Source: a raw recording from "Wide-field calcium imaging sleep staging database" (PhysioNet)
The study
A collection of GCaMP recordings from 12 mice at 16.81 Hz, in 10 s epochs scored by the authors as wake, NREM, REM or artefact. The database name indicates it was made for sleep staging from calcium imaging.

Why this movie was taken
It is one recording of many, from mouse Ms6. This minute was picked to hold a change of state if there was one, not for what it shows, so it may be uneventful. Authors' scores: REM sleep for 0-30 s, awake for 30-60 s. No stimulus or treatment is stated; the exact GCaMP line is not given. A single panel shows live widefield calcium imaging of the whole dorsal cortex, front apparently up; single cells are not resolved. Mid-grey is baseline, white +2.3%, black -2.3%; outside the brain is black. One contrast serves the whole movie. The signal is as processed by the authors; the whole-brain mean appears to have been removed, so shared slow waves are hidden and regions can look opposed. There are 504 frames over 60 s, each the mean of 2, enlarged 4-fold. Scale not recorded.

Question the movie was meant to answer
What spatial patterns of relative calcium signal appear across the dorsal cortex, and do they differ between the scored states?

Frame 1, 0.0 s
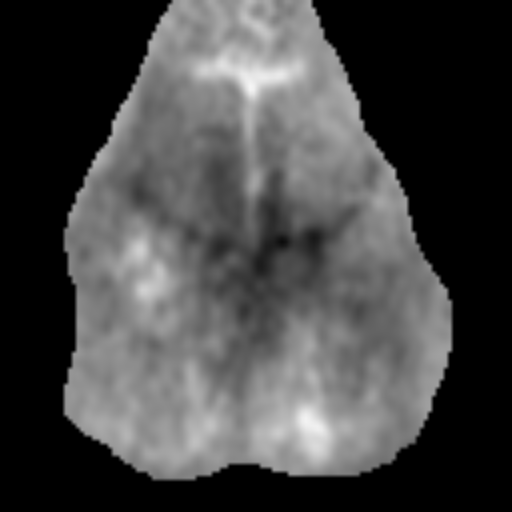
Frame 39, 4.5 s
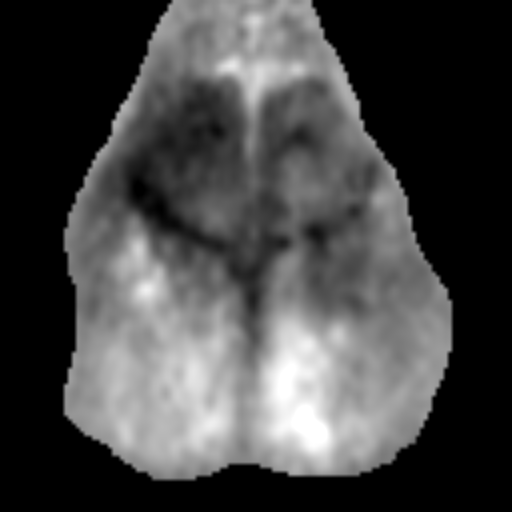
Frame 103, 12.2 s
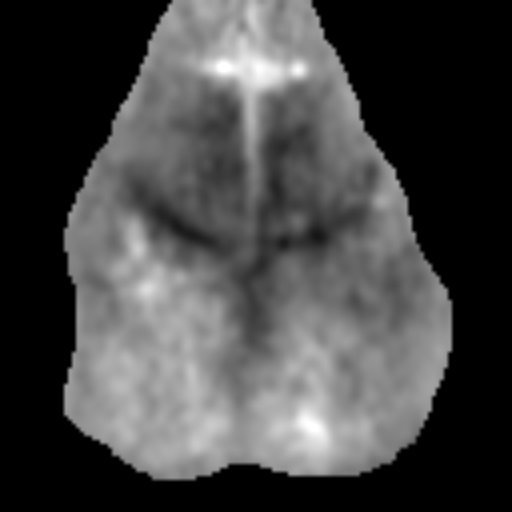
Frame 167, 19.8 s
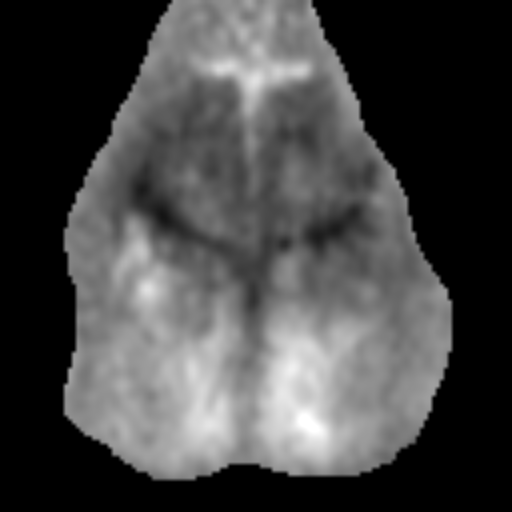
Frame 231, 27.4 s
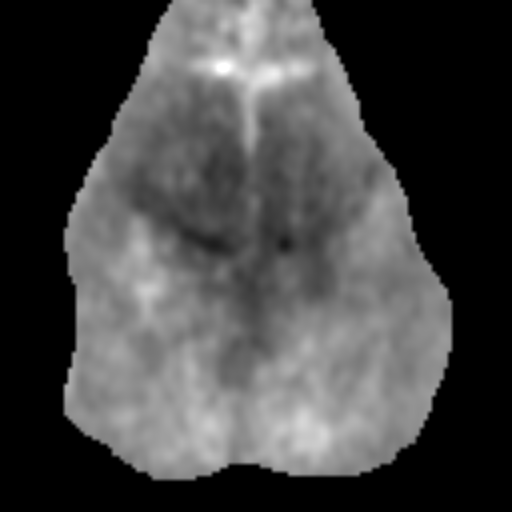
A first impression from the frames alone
Much of the REM-versus-wake difference looks like one fixed map that shrinks, crosses zero and inverts. Seen: the frontal low, posterior high, caudal focus, lateral somatosensory focus, dark oblique bands and bright anterior T of REM all return with opposite sign from about 51 s. In between, at 42-46 s, the field is almost featureless. Inference: subtracting one whole-brain mean leaves each pixel with its own excess or deficit of any shared signal. The residual map would then be pixel gain minus average gain, scaled by the hidden global signal. Non-neural structures such as bands, vessels and possible expression hot spots would flip together with cortex, as they do here. On this reading the flat epoch marks a zero crossing of a shared calcium or blood signal, and the late 'frontal wake map' may report a change in that global level instead of a regional switch. The notes suggested uncorrected blood volume; a gain map of the subtracted mean is a separate and testable cause.

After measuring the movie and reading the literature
REM map reverses on waking; cause still open
After one mouse was scored awake from REM sleep, nearly its whole map of relative cortical brightness turned into its own negative, skull-seam-like bands and the midline vessel region included, and a single shared signal could not account for every change, although it may still account for most of the reversal.

The test that would settle the cause, regression on the unsubtracted global signal with a haemoglobin channel, cannot be run on these data. What follows is therefore about pattern, in one mouse.

The observation is right. In Ms6_fc1 the REM map (frontal low, posterior high, dark oblique bands, bright anterior T, two foci) returns inverted in late wake, r = -0.98, and all five features measured invert by a factor of 0.97 to 1.17. One component holds 83% of the movie. The near-flat field surrounds its zero crossing at 45 s, although the REM map outlasts the scored REM by about 10 s. Movement, clipping and repeated frames do not account for it. Mean removal, and possibly measuring each pixel from its recording mean, could have produced the exact opposition of sign: anything either side of the reference inverts.

The reader inferred a fixed gain map times one hidden global signal. In its strict form this fails in 3 of 3 movies from this mouse: within REM, the posterior-minus-frontal axis varies but the structures do not follow it in proportion (4 of 4 structures in each), whereas a one-map simulation with fast noise gives 0.93 to 0.99. A looser form survives. When I add the movie's own residuals, shifted in time, to one map, most of the low slopes and the whole 8 s spread of flip times are reproduced. In NREM of Ms6_fc3 the structures follow the axis partly (0.13 to 0.41). The reader's word 'much' may therefore be right.

The best account is a slow state-linked map bearing fixed structures, with independent cortical frontal/posterior variation on it. The coarse part is known: REM-like occipital activity and a wake-biased opposite pattern were reported after global signal regression (PMC9653484). Blood volume is a plausible source of the slow part (PMC7758068), and its optical effect is uneven over cortex (PMC12119086), but reported recovery on waking is faster than this reversal, and sinus polarity differs between mice. This is inference.

Repeats: of 5 other movies, Ms6_fc5 shows a weaker, uneven reversal (axis -0.66, T -0.13); Ms6_fc3 shows the REM map (r 0.90); Ms2_fc7 and Ms9_fc2 do not reverse; Ms7_fc9 reverses a different map from wake to NREM.

The caution stands that late frontal brightness cannot be read as a purely regional switch. What lies beneath it is open.

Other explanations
1. Strict first-reader model, one pixel-gain map times one hidden signal with nothing else but fast noise: about 3% (fails in 3 of 3 Ms6 movies). Looser version, gain map times a hidden global signal producing most of the reversal, with independent regional activity on top: not excluded, about 40%, and compatible with my best explanation. If the mean was removed by pixelwise regression, a constant gain map would largely be gone; the record does not say.
2. Blood volume, uncorrected or mis-corrected, as main source of the slow map: about 40%, overlapping with 1. For: vessel- and suture-like structures, state order on the axis in Ms6 (REM +1.05 to +1.35, NREM 0.00, late wake -0.69 to -1.39). Against: reported recovery on waking from REM is within seconds, here it spreads over about 38-52 s; sinus polarity by state differs between Ms6 and Ms7.
3. Purely neural regional switch: fits the coarse reversal, not bands and sinus reversing with it; about 5% as sole cause.
4. Reference effect: if dF/F is taken about each pixel's recording mean, states on either side have opposite maps by arithmetic. Probably contributes; baseline not recorded.
5. Movement, clipping, repeated frames: not supported.

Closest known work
Nearest, opened: PMC9653484, widefield calcium imaging in sleeping mice after global signal regression, baseline the recording mean. Same: motor cortex suppressed and visual/retrosplenial raised in REM; REM-like to REM-opponent patterns 23:1 in REM, 1:3.2 in wake, 1:1.1 in NREM. This covers the coarse reversal. Left as new: that suture-like bands, the anterior T and local foci reverse with it in this dataset, a caution about processing more than biology; passages, not every figure, were read.
PMC7758068 (opened): total haemoglobin rises in NREM, more in REM, reverses within seconds on waking. No GCaMP map.
PMC12119086 (opened): spatially uneven haemodynamic occlusion with activity-independent GFP, about 1%; awake only.
PMC6776616, PMC8026854 (abstracts only): topography of the human fMRI global signal; the general idea is known.

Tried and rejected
My first report used unequal flip times and a fast-noise simulation as evidence that one map fails. On rechecking, shifting the movie's own residuals in time reproduced both the spread of flip times and most of the low slopes; the flip-time argument is withdrawn and the slope argument narrowed to the strict model. That null itself is imperfect: shifted residuals bring transition-related structure into REM.
First T region had 11 pixels and the band region included frontal cortex; remade. Whole-map coarse and fine time courses agree at r 0.99 in the main movie, which favours one dominant map. Fast-band maps do not lack the structures (fine r 0.65-0.90). Sinus brightness as a blood marker was dropped: polarity inconsistent. Pixelwise regression on the global signal is impossible here.

